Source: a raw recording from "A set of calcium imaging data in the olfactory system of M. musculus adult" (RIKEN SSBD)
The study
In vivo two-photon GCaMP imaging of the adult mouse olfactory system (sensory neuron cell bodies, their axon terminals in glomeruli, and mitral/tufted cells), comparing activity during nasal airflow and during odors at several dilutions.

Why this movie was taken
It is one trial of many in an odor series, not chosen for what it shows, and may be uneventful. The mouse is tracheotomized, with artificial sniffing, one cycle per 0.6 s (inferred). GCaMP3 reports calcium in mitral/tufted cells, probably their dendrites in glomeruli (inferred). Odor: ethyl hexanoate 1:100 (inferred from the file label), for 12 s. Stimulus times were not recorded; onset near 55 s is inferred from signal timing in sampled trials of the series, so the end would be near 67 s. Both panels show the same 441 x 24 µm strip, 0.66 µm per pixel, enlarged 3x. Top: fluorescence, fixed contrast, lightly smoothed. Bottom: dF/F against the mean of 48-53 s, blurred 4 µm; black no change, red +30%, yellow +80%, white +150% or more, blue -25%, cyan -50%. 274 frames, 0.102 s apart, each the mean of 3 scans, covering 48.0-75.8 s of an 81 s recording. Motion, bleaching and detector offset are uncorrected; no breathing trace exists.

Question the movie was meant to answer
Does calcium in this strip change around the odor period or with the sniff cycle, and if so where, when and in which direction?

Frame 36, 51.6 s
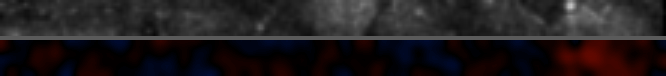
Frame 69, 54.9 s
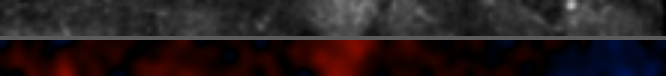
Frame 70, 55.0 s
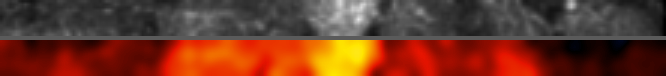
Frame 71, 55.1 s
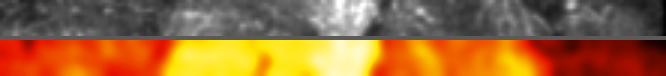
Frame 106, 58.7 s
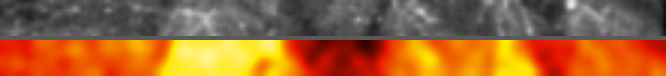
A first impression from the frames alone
Neighbouring glomeruli change their phase within the sniff cycle after odor and do not return by the end. Earlier measurements: before odor the areas rise nearly together; the end patch lags the far stretch by about 0.3 s as its response decays and by about 0.24 s after odor. The sampled frames agree in direction: near 75.0 s the far stretch is high while the end patch is low and the adjoining stretch dips slightly below baseline. So two abutting areas are out of step across one border under the same pump rhythm. Inference: recent odor may leave a changed excitation-inhibition balance, a change in sensory input timing, or a slow calcium component that shifts the apparent peak. A phase shift outlasting the stimulus would mean that respiratory phase reports recent odor history. It could also arise if airflow drives one and residual odor drives the other.

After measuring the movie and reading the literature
Sniff rhythm flips after odor in some glomeruli
After a 12-second smell ends, most of one imaged strip of a mouse's olfactory bulb pulses about half a sniff cycle out of step with its timing before the smell, while one stretch keeps its old timing, in all four repeats examined.

The controls that would decide the cause (blank trials, weaker dilutions, sensory-terminal imaging, a pump trace) are not available, so what follows establishes an event in one field, not its mechanism.

Before odor the strip rises and falls nearly together with the artificial sniff, about 1.66 Hz: R2 and R3 lie within 16 ms of the left stretch R1, and R4 and the end patch R5 lead by up to about 75 ms. During ethyl hexanoate R1, R2 and R4 pulse together, about five to thirteen times deeper. R3 and R5 shoot up and collapse, and R5's remaining weak rhythm is already half a cycle late.

When the inferred odor period ends near 67 s, R2 and R4 flip within one or two seconds while R1 keeps its timing. From 70 s R5 recovers to about 50% above baseline and pulses almost twice as deeply as before odor, 232-248 ms behind R1. In all, five of five other regions are reversed in 4 of 4 trials at 70-75.8 s, and none before odor. Phase switches sharply at the R1/R2 border.

The reader is right about the shift, with corrections: the end patch changes at odor; its border with R4 is nearly in step afterwards (67-113 ms); and later trials start with normal phase, so it probably resets between trials.

Projection and averaging do not explain it: three-scan averaging treats every region alike, clipping is confined to the odor peak, and detrending degree, fit frequency and gap subtraction leave the reversal. Against my reading: the dark gaps also reverse, and after 73 s R2 and R4 are hardly stronger than the gaps, so haze may carry them; R4b is unstable in short windows; sniff-locked motion about doubles after odor, though to only 0.06 of a pixel; the excerpt stops at 75.8 s. R5 and late R3 stand well clear of the gaps.

The cause is inferred. I favour altered sensory drive, such as clean-air pulses diluting leftover odor: R2's reversed rhythm fades with its tail. But R3's grows with almost no tail, R5 is reversed during odor too, and R1 has a large tail without reversal. Lateral inhibition or lost airflow drive remain open. "Phase reports odor history" is not separated from leftover odor.

The nearest opened paper reports a mitral-cell advance of about 60 ms during odor (PMC7378796). What remains new is a near half-cycle reversal outlasting odor. The probable source (Iwata 2017) and Patterson 2013 could not be read, so novelty is provisional.

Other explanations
1. Lateral inhibition by glomeruli still active in phase, such as R1: about 30%. For: reversed regions dip when R1 peaks; R5 is reversed while suppressed during odor; R3 reverses without a tail. Against: R2 and R4 stay in phase during odor, when R1 is strongest; PMC8059884 (abstract and passages) finds suppressed M/T calcium nearly always paired with suppressed glutamate input. Untested here.
2. Loss of airflow-locked input in adapted receptors, unmasking an opposite component: about 15%. For: R3's rhythm vanishes (0.067 to 0.007) before the opposite grows. Against: R5's rhythm ends larger than before (0.135 vs 0.077). Untested.
3. Out-of-focus haze: the dark gaps also reverse, at 0.001-0.0045 raw at 70-73 s, against 0.006-0.009 in R2, 0.005-0.011 in R4, 0.004-0.006 in R3 and 0.020-0.026 in R5. It could explain late R2 and R4, not R5 or late R3. R3's weak in-phase rhythm during odor may also be haze.
4. Motion, focus, blood flow: about 4%. Lateral sniff-locked shift rises from 0.017-0.029 to 0.037-0.056 of a 2 µm pixel and a bright spot's modulation from 1-3% to 4-5%: the direction is unfavourable but too small, and R1 does not reverse. Axial motion and haemodynamics unmeasured.
5. Slow calcium or detrending: under 2% (half-cycle size).
6. Display clipping: only at the odor peak (R3 up to 39%); the early-odor R3 phase is not used.

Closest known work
Nearest opened: PMC7378796. Same: odor changes sniff phase of M/T cells (putative mitral spikes advance from 268.6 to 206.7 ms after inhalation, tufted unchanged). Differs: about 60 ms, during odor. What is left as new: a near half-cycle reversal, region by region, that outlasts odor by at least about 9 s.
PMC6397952 (opened, passages): M/T responses depend on the previous sniff's concentration. Same: odor history matters. Differs: response to concentration steps, not phase in clean air.
PMC8059884 (opened, passages): diverse glutamate input dynamics incl. slow return after offset. Differs: no post-odor sniff phase in passages read.
PMC3610170 (opened, passages): M/T glomerular GCaMP2, sniff-triggered responses that habituate. Differs: no phase reversal in passages read.
PMC3761593, Patterson 2013, odor afterimage (title; not in the open collection): likely nearest for post-odor persistence, unread.
Iwata 2017: probable source, unread.

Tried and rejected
Clock slip: frequency near 1.66 Hz, R1 keeps its phase. Duplicate frames: none; clipping: odor peak only. Lateral motion: small but doubled after odor; registration may be pulled by activity. Deconvolution: a fixed filter must leave lags equal, so it is a check of code, not evidence about kinetics that change. Off-frequency null, 40 of 40 passed. Detrending degree, fit frequency, gap subtraction: reversal survives; R4b pre-odor lags become unstable (+32 to -111) after gap subtraction. Haze not excluded for R2 and R4 after 73 s. Reversed rhythm proportional to tail: R2 yes, R3 no. Three-scan averaging: about 6 samples per cycle at 9.8 Hz, the same for all regions, cannot create a relative reversal; an aliased fast rhythm near 8.2 Hz is conceivable but unlikely at the pump frequency in every trial (inference). Excerpting hides 75.8-81 s, so recovery within the trial is unknown. Not possible: pump trace, blanks, dilutions, input imaging.

